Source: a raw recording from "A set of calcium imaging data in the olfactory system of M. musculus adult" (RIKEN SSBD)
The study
In vivo two-photon GCaMP imaging at several levels of the adult mouse olfactory system, comparing activity during nasal airflow (natural breathing, artificial sniffing or continuous flow) and during odors at several dilutions.

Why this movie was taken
It is one recording of a series with two-odor mixtures under periodic or continuous airflow. Here the label indicates an ethyl hexanoate + benzaldehyde mixture at 1:10000 (proportions unknown) with continuous airflow instead of sniff pulses; the odor itself may be pulsed. The target is olfactory bulb mitral/tufted cells, inferred to be dendrites in glomeruli; GCaMP variant not recorded. Both panels show the same 509 x 24 µm strip, 0.66 µm per pixel. Top: fluorescence (gray). Bottom: dF/F against the mean of 41-46 s, blurred; black no change, red +30%, yellow +80%, white +150% or more, blue -25%, cyan -50%. The 188 frames, 0.106 s apart, each average 3 scans and cover 41.0-60.8 s of a 315 s recording. Stimulus times are not recorded; the first of six odor presentations is inferred to start at about 48 s, from signal timing in sampled trials of the series. No motion or bleaching correction. The recording was not chosen for its content and may be uneventful.

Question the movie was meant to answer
Does fluorescence in the strip change around the inferred odor time under continuous airflow, and if so where, when and in which direction?

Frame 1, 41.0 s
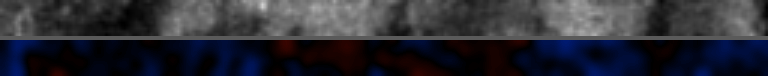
The strip most likely crosses a row of olfactory bulb glomeruli, where mitral and tufted cells spread their apical dendritic tufts. GCaMP-bright patches roughly 45-85 µm wide, separated by darker gaps, fit tufts divided by periglomerular cell bodies, neuropil or vessels, though the identification is inferred. From other work, each glomerulus gathers axons of sensory neurons expressing one odorant receptor. Their glutamate depolarizes the tufts, calcium enters and GCaMP brightens, while periglomerular and short-axon cells inhibit the same tufts or neighbouring ones. Some glomeruli can therefore be excited by an odor and others suppressed.

Sniffing normally delivers odor in pulses, and airflow alone can drive some sensory neurons mechanically. Here steady flow removes that rhythm, so the experiment asks which glomeruli the ethyl hexanoate and benzaldehyde mixture recruits or silences, and whether responses last or adapt.

At present the tufts are probably in their pre-odor state, about 7 s before the inferred first presentation. Calcium lies close to the baseline mean: the central glomeruli are slightly above it and those toward both ends slightly below, with no strong transient. Such weak, patchy deviations could be spontaneous or airflow-related activity, but one frame cannot separate these from photon noise or small tissue movement.

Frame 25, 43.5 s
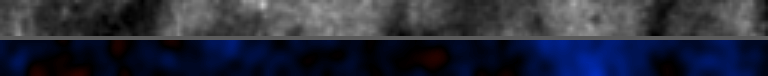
The putative tufts remain at a fluctuating resting level, with no sustained excitation or suppression before the inferred odor. GCaMP rises weakly across most of the row at 41.4 s, most in a broad, bright glomerulus near one end, which then dips about 12% by 42.2 s. At 42.9 s nearly every territory rises together, by up to about 15%, and is back near rest within 0.3 s. At 43.5 s calcium is low again over much of the row, again most clearly in the broad glomerulus, which had been near baseline 0.4 s earlier. The centre-versus-ends difference noted at 41.0 s did not last, so it was not a stable pattern.

Glomeruli with different receptors would change together if they shared an input, such as airflow-driven sensory neurons or bulb-wide inhibition. The tissue shifts sideways by well under 1 µm, so lateral movement cannot produce these swings, but pulsation in depth or changing blood absorption could act on all territories at once. The latest dip is therefore not yet evidence of inhibition. These swings set the level an odor response must exceed.

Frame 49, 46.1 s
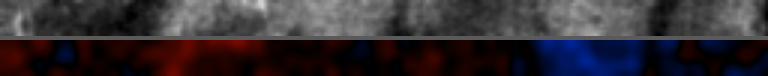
The broad, bright glomerulus near one end fluctuates partly on its own before the inferred odor. Its GCaMP signal recovers from the 43.5 s dip, rises about 9% at 44.4 s, falls to about 10% below rest at 44.7 s, rises again to about 10% from 45.2 to 45.8 s, then is about 9% below rest by 46.1 s. Each change fills this tuft territory and largely stops at its borders. The glomerulus across the dark gap is raised at 44.8 s, when the broad one is not, but rises with it at 45.3-45.6 s. At 46.1 s tufts toward the opposite end brighten weakly as the broad one dims.

This partly local timing weakens the shared-input and blood-absorption explanations given at 43.5 s, though movement in depth remains possible. In other work, external tufted cells burst spontaneously (PMC5776129), and such bursts could drive the tufts of one glomerulus together; something similar may act here. Because the baseline mean includes the high phases, the dips may be pauses between bursts rather than active inhibition. No sustained response is visible.

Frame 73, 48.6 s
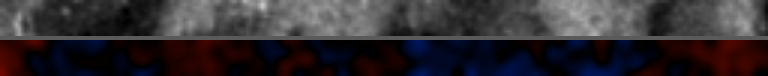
The tufts are still at fluctuating rest, and the inferred odor onset near 48 s has passed without a distinct response so far. At 47.8 s the broad glomerulus dims along with the dimmer territory beside it and a patch toward the opposite end, while the bright glomerulus between them stays near baseline. Within 0.2 s the broad one swings to about 14% above rest and the dimmer territory to about 8%. Both are close to baseline again by 48.2-48.6 s. So brief a rise, barely larger than the one at 42.9 s, does not mark odor arrival, and a dip no deeper than the one at 42.2 s is not odor-evoked inhibition.

The glomerulus across the dark gap rises about 9% at 46.5 s and 16% at 47.5 s while the broad one is near or below rest, so no single bulb-wide input explains everything. Probably local bursting is mixed with partly shared drive or movement in depth. Odor may not yet have reached the receptors, since its timing is inferred, or calcium may still be building.

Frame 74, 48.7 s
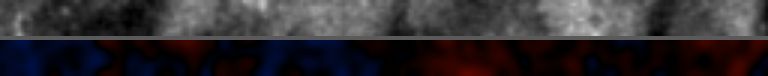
The tufts in the dimmer territory beside the broad glomerulus may be starting to gain calcium, about 0.7 s after the inferred odor onset. Their GCaMP goes from slightly below baseline to slightly above in 0.1 s, most strongly away from the dark gap on their inner side. The broad glomerulus goes from partly below baseline to near or weakly above it, while the one across the next gap stays raised. Sensory glutamate reaching these glomeruli could produce such a rise, but it is no larger than the earlier swings and has lasted only one frame.

At the opposite end, tufts move from raised to lowered, and part of the central bright glomerulus dims. Lateral inhibition could do this, but so complete a reversal in 0.1 s is faster than many GCaMP variants decay, so noise or tissue movement is more likely. If odor is driving the dim territory, its calcium should stay up or climb over the next frames.

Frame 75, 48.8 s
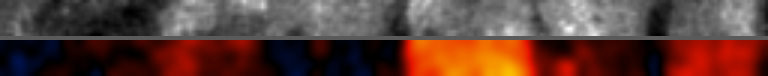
The tufts in the dimmer territory next to the broad glomerulus are now strongly excited, the first response to clearly exceed the resting swings. Their GCaMP signal goes from just above baseline to roughly 40-60% above it in 0.1 s. The same fine structures brighten in place, which argues against tissue movement. The rise fills about 85 µm and stops sharply at both borders, so this territory is probably one glomerulus whose tufts share a receptor-specific input. Glutamate from its sensory axons, perhaps amplified by external tufted cells, could depolarize them together. At about 0.8 s after the inferred onset, this fits odor arrival and supports the tentative start at 48.7 s.

The glomerulus across the next gap rises more modestly, to about 20-25%, while the broad one between them gains under 10% on average, patchily. This selectivity argues against uniform airflow drive. The central glomerulus on the leader's other side stays near baseline apart from one spot, while a bright territory beyond it, toward the far end, gains about 13%. The dips toward the far end shrink, weakening the lateral inhibition suggested at 48.7 s.

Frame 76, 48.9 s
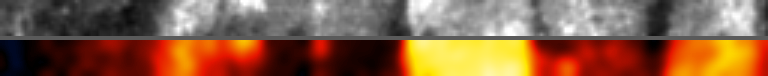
The mixture is now recruiting several glomeruli together, at different strengths. Tufts in the leading glomerulus keep gaining calcium, their GCaMP signal going from roughly 40-60% to about 85-115% above baseline, still confined by the same sharp borders. The glomerulus beyond the broad one climbs from about 22% to 50-75%. The bright territory beyond the central glomerulus, only weakly raised 0.1 s ago, reaches about 20-60%. Its rise is uneven, with two stronger patches flanking a weaker middle, so it may hold two glomeruli or unequally driven tufts. The central glomerulus itself has gained only about 7%, mostly in one spot.

Receptors with different affinities for the two odorants could produce this grading and staggering; in other work, mitral and tufted cells vary widely in latency even for a single inhalation (PMC6597857). Slow GCaMP rise could also make weaker responses merely look later. The broad glomerulus joins too, rising to about 20% on average and 30% in patches, though some of this may be light scattered from its neighbours. No inhibition is evident yet, though excitation could mask it.

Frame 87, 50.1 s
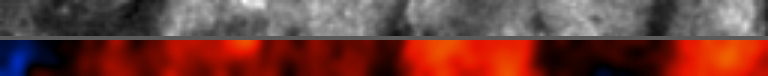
The odor response comes in two waves about 0.6 s apart and then ends. Calcium in the leading glomerulus peaks at 49.1 s, eases from about 115% to 83% at 49.4 s, peaks again at 49.7 s and falls from about 74% to 34% between 49.9 and 50.1 s. The glomerulus beyond the broad one and the two-patch territory follow the same phases, as does the broad one, which reaches about 30% in both waves before nearing baseline. Two pulses of sensory drive, or renewed bursting after a first round of inhibition, could produce this. Recordings of this strip with sniff-pulsed airflow show the same two waves, so steady flow did not create them.

The common decline, with a half-time near 0.2 s in the leader, fits sensory drive stopping while residual calcium clears. The central glomerulus joins late, peaking near 29% at 49.3 s between its neighbours' waves. It may follow a slower input, or be held back by inhibition when they are most active.

At the far end, a fine process and its surroundings drop about 10% on average and 15-20% at the core from 49.2 s. Starting with the excitation and outlasting single resting dips, this is the first plausible odor-evoked suppression.

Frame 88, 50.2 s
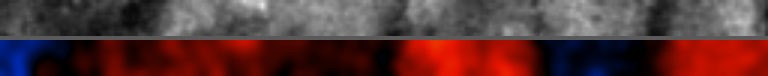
The excited glomeruli keep losing calcium together, so the odor response is winding down. GCaMP in the leading glomerulus eases from about 34% to 24% above baseline within its sharp borders, and in the one beyond the broad glomerulus from about 36% to 23%, so the leader's advantage has gone. The two-patch territory falls from about 22% to 14% and the central one from 12% to 5%. Each loses roughly a third or more of what remained in 0.1 s, as expected when residual calcium is cleared and GCaMP releases it after sensory drive stops.

The broad glomerulus crosses from about 4% above baseline to 3% below. Periglomerular or short-axon inhibition from its active neighbours could do this, but so could the same loss of calcium, and the dip is well within its resting swings.

At the far end, the lowered patch keeps its depth of about 10%, now for a second. It stays low while its excited neighbours fade, which supports a lasting decrease rather than flicker.

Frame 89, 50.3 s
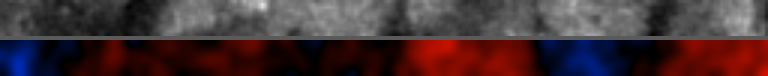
The excitation keeps draining at the same fractional rate, while the broad glomerulus falls slightly below its resting calcium between two glomeruli that are still active. GCaMP in the leading glomerulus eases from about 24% to 16% above baseline and in the one beyond the broad glomerulus from about 23% to 15%. The two-patch territory and the central glomerulus are nearly back to baseline. A constant proportional loss suits clearance of residual calcium and GCaMP decay, with no further sensory input needed.

The broad glomerulus goes from about 3% to 6% below baseline, reaching 10% mostly on the side facing the leader. Periglomerular or short-axon inhibition recruited by its neighbours could do this, and so could a pause in its own bursting. Its resting dips were larger, so suppression here would need to outlast those sub-second dips to be convincing.

The far-end patch stays about 10% low, now for over a second, which strengthens the case for real suppression there.

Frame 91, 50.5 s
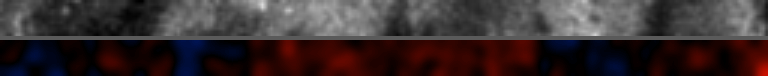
The odor-evoked excitation has nearly run out, roughly 1.7 s after it began. Calcium in the leading glomerulus falls from about 16% to 7% above baseline and in the one beyond the broad glomerulus from about 15% to 4%, apart from its outer edge. The two-patch territory is at rest, while the central glomerulus edges up from about 2% to 7%, so the earlier ranking has disappeared. The leader's whole fall since 49.9 s follows one smooth exponential, so sensory drive probably stopped at about that time and left only calcium clearance and indicator decay.

The low regions recover together. The broad glomerulus returns almost to baseline, so its dip does not outlast its resting swings and is not convincing suppression. The far-end patch goes from about 10% below baseline to near rest, after a little over a second. Ending just as the excited glomeruli quieten, it behaves like odor-driven lateral inhibition being lifted, although a local refocusing of its fine process remains possible.

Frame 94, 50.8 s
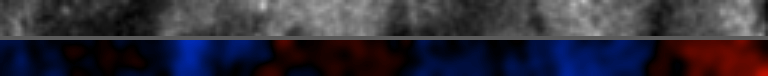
The leading glomerulus has lost its odor-evoked calcium, about 2 s after the response began, and its neighbours now diverge. Its GCaMP signal passes through near-baseline levels and ends about 4% below rest. Ended sensory drive accounts for the loss. Feedback inhibition or afterhyperpolarization could produce an undershoot, but this one is still within the resting swings.

Across the dark gap, tufts rise again from about 4% to 11% above baseline over 0.2 s, while the broad glomerulus beside them goes from about 3% above to 9% below. These opposite changes argue against a shared dimming. Renewed bursting on one side and lateral inhibition or a pause on the other are plausible, though similar opposition occurred before odor.

The two-patch territory, excited a second ago, now sinks to about 8% below rest, most in the half nearer the far end, while the central glomerulus between it and the leader stays slightly raised. The far-end patch itself remains close to rest, so its suppression has ended with the odor response.

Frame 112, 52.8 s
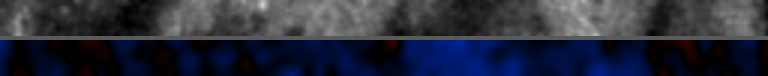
Odor-driven excitation is over, but several glomeruli now sit below their resting calcium. The broad glomerulus has stayed low for about 2 s, by roughly 8% on average and between 4% and 14%, a longer low period than any it showed before odor. Slow periglomerular or short-axon inhibition, or less spontaneous bursting, could hold the tufts down; focal drift and altered blood absorption remain alternatives.

The two-patch territory is also low, by 5-10%, until about 52.2 s and then nears rest. The leader hovers a few percent below and reaches about 9% below at 52.8 s. Both had been excited, so after-inhibition or slow potassium currents following strong firing are plausible. The central glomerulus instead stays at or up to 6% above rest through 52.2 s, so a dimming shared by the whole row cannot account for the low state.

The far-end patch fluctuates around rest, with one brief dip of about 9% near 52.5 s and no lasting suppression. The rise across the dark gap has gone by 51.2 s, so it did not mark renewed odor drive.

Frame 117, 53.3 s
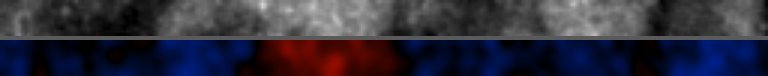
The bright central glomerulus is gaining calcium on its own, about 3 s after the odor response ended. A weak rise appears at about 53.1 s and builds to roughly 10% above baseline by 53.3 s, filling some 85 µm and stopping at the territory's borders. The odor leader does not rise above rest, so a fresh pulse of mixture is unlikely. External tufted cells may burst and drive these tufts together, or this late-responding glomerulus may retain some activity after the odor. Movement in depth could contribute, but sideways shift here is negligible.

The leader stays about 10% below rest from 52.8 to 53.2 s, then returns most of the way. A low period this long and deep was not seen before odor, which makes after-inhibition plausible, though it is brief. The broad glomerulus dips about 11% again, then partly recovers. Tufts across the dark gap and in the two-patch territory fall to about 7-9% below rest as the leader recovers, so lateral inhibition from the central burst cannot be uniform.

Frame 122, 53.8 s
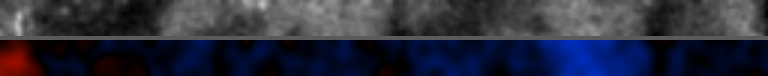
The central glomerulus ends its burst. Its calcium peaks at about 15% above baseline on average, 20-25% in its brightest parts, at 53.4 s, eases over the next 0.2 s and is just below rest by 53.8 s, fitting a brief, self-limited event rather than renewed odor drive.

The broad glomerulus and the leader brighten weakly at 53.4-53.5 s, then lose the gain. The broad one falls much further, from near baseline at 53.6 s to about 13% below by 53.8 s, while the leader drops about 5% below rest. Tufts across the dark gap recover meanwhile, so uniform dimming cannot explain this. A pause after weak bursting, or periglomerular inhibition, could. The low state of the broad glomerulus was therefore only interrupted.

At the far end, the patch that was suppressed during odor gains about 15% from 53.5 s. Its fine process brightens by about a third, while a bright spot about 30 µm away does not change with it. Calcium entry into this process is therefore at least as likely as refocusing, which would also have to be very local.

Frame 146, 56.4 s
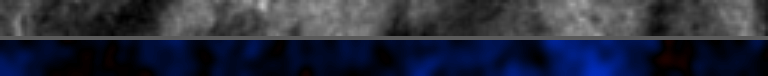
The row stays at fluctuating rest, with no new odor-like response. Tufts in the odor leader rise briefly to about 10% above baseline at 54.6 s, up to the border with the broad glomerulus, while the two-patch and central territories gain about 4%. All have largely gone by 54.9 s, and the leader is about 7% below rest by 55.5 s. Weak bursting with some shared drive could explain this, but it is far smaller and shorter than the odor response.

The broad glomerulus keeps swinging, with dips of 13-15% at 53.9-54.0 and 55.3 s and of 11% at 56.4 s, but its high phases only approach rest, whereas before odor they passed it by 8-14%. Its whole range has shifted down. Ongoing inhibition, or weaker bursting, would fit better than isolated pauses, but slow focal drift, bleaching or altered blood absorption could also lower it.

At the far end, the gain goes by 54.2 s and returns more weakly at 55.1-55.3 s as the fine process brightens again. This recurs in one place, as bursts of one dendrite or local refocusing would.

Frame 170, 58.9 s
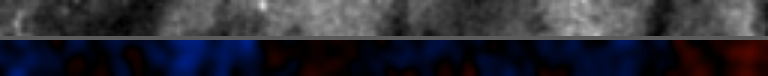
The central glomerulus gains calcium repeatedly without renewed odor drive. Its GCaMP signal rises at 56.5 s, holds about 7-9% above baseline to 57.1 s and is near rest by 57.5 s. It rises again to about 7% at 57.9 s, with only a trace at 58.9 s. Each rise fills the same territory, stops near its borders and repeats the pattern of fine structures seen in the 53.4 s burst, while the leader, apart from a 4% rise at 56.6 s, stays at or below rest. Spontaneous external tufted cell bursting, suggested at 53.3 s, fits this recurrence. So would lingering activity after odor, since before odor this glomerulus was the steadiest of the row.

Tufts across the dark gap rise about 4-7% at 57.6 and 58.7-58.9 s, when the centre is quiet, and dip about 9% at 57.9 s. Lateral inhibition could produce this partial opposition, but it is too irregular to establish.

The broad glomerulus moves between about 14% below rest and rest without passing above it, so its lowered range persists. By 58.9 s it is only about 4% low, which argues against steady bleaching.

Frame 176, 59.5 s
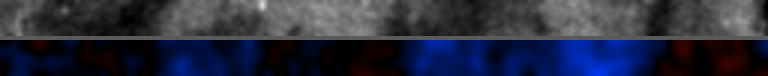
The central glomerulus bursts again, about a second after its last rise, still without odor-like recruitment of the leader. Its GCaMP signal goes from near baseline at 58.9 s to about 15% above it by 59.1-59.2 s, fills the same territory of roughly 80 µm, and is nearly gone by 59.4 s. A spot of about 10 µm inside it brightens most, to about 30%, perhaps a strongly active dendrite or small cell body. The tissue does not shift sideways here and the brightening repeats the pattern of earlier bursts, so shared calcium entry through the tufts, perhaps led by external tufted cells, is more likely than lateral movement.

The two-patch territory toward the far end rises weakly as the centre fades, then drops. From 59.4 s the leader and broad glomerulus fall together, to about 8% and 14% below rest, while tufts across the dark gap end slightly raised. Inhibition following the central burst could do this, but such dips have also occurred without a burst.

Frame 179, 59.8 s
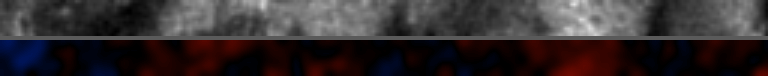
The broad glomerulus abruptly leaves its low state, with the fastest rise it has shown, even during the odor response. Its GCaMP signal is about 17% below rest at 59.6 s and 12% below at 59.7 s, then about 6% above by 59.8 s, 14% in patches, across most of the territory. Rebound is plausible: external tufted cells burst spontaneously (PMC5776129), and release from periglomerular inhibition could let them fire. Small unlabelled spots, perhaps cell bodies, stay roughly in place as bright points appear around them, favouring calcium entry over sideways movement, but refocusing remains possible and the rise has lasted only one frame.

The leader recovers only to about rest, so this does not resemble renewed odor drive. Tufts across the dark gap rise about 8% by 59.7 s, then fall as the broad glomerulus brightens, arguing against uniform brightening. The two-patch territory switches from about 5% low to 5% raised at 59.7 s. This staggered recovery weakens lasting inhibition after the central burst.

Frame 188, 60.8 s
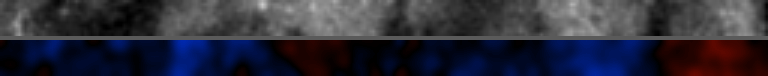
The broad glomerulus ends its brief high-calcium episode: its GCaMP signal peaks about 12% above rest at 60.0 s, is slightly raised at 60.1 s, falls about 10% below by 60.3 s, nears baseline at 60.5 s and is again about 9% low by 60.8 s. This fits a self-limited burst followed by a pause or periglomerular inhibition. Most of the row also dims slightly at 60.3 s, so a shared input or movement in depth contributes.

Tufts across the dark gap stay low at 60.5 s as the broad glomerulus recovers, then rise to about 7% as it falls. Reciprocal inhibition could explain this, though the central glomerulus also brightens by 5% at 60.7 s, suggesting independent bursts. The leader stays near or slightly below rest, so odor drive has not returned.

Over this segment, the clear odor response is the graded, two-wave excitation from about 48.8 to 50.5 s, with a drop in one far-end patch lasting as long. Afterwards the broad glomerulus stayed below its earlier range for about 9 s. The excitation ends as early in recordings with sniff-pulsed flow, which favours odor offset over adaptation to steady flow, though valve times are missing.

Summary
The strip probably crosses a row of olfactory bulb glomeruli, where sensory axons sharing a receptor release glutamate onto mitral and tufted cell tufts, and local interneurons inhibit them. GCaMP reports the resulting calcium. From 41.0 to 48.7 s, putative tufts swung irregularly by up to about 15% around rest, sometimes one territory at a time and sometimes together. At 48.8 s a dim territory about 85 µm wide jumped roughly 50% above baseline within sharp borders. The leader peaked near 115%, the glomerulus beyond its broad neighbour near 83%, a two-patch territory toward the far end near 61%, and the broad and central glomeruli near 30%, the central one about 0.2 s late. All but the central one peaked together in two waves, at 49.1 and 49.7 s. The leader then decayed smoothly, with a half-time near 0.2 s, to near baseline by 50.5 s. A far-end patch fell about 10% while the others were excited. Afterwards the broad glomerulus stayed about 6-8% low for 9 s, the leader and two-patch territory less so, while the central glomerulus rose repeatedly (53.4, 56.5-57.1, 57.9 and 59.2 s).

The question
Yes. Fluorescence rises around the inferred odor time: rest persists through 48.7 s, 48.8-49.9 s show graded excitation in two waves, and 49.9-50.5 s its decay. The leader responds most, then the glomerulus beyond the broad one, the two-patch territory, and the broad and central ones. One far-end patch decreases, from about 49.2 to 50.4 s. Three other recordings of the same strip show excitation with the same main responders at nearly the same time, so it is odor-locked, not chance. Under sniff-pulsed flow most territories oscillate every 0.6 s before odor; here that rhythm is largely absent, yet the odor response has the same two waves and similar length. Steady flow therefore removes the airflow rhythm without prolonging the response, which favours odor offset over adaptation; valve times would settle this.

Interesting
1. A fine process and its surroundings at the far end drop for just over a second during the excitation, then recover as it ends. The drop exceeds any resting period of that length and recurs with this mixture under sniff-pulsed flow, but is weak with the other mixture label. Lateral inhibition by periglomerular or short-axon cells is likely, local refocusing possible. Confidence is moderate. A calcium-independent red marker and blocking GABA receptors would test it.

2. The central glomerulus responds late and then brightens repeatedly, in the same pattern of fine structures, without the leader. It was much steadier before odor, and in both recordings of the other mixture label it stays raised, by about 10-20%, for 10 s. Lingering mixture-dependent activity is therefore at least as likely as spontaneous external tufted cell bursting. Presenting each odorant alone, with longer odor-free imaging, would separate them.

3. After odor the broad glomerulus rarely reaches rest for 9 s, and the leader dips about 10% at 52.8-53.2 s. A lowered leader and broad glomerulus recur in all four recordings, and the leader's undershoot is deeper (about 15%) under sniff-pulsed flow. Slow inhibition or afterhyperpolarization fits, but altered blood absorption or slow focal shift could contribute. Averaging all six presentations, with a red marker and GABA blockade, would distinguish these.

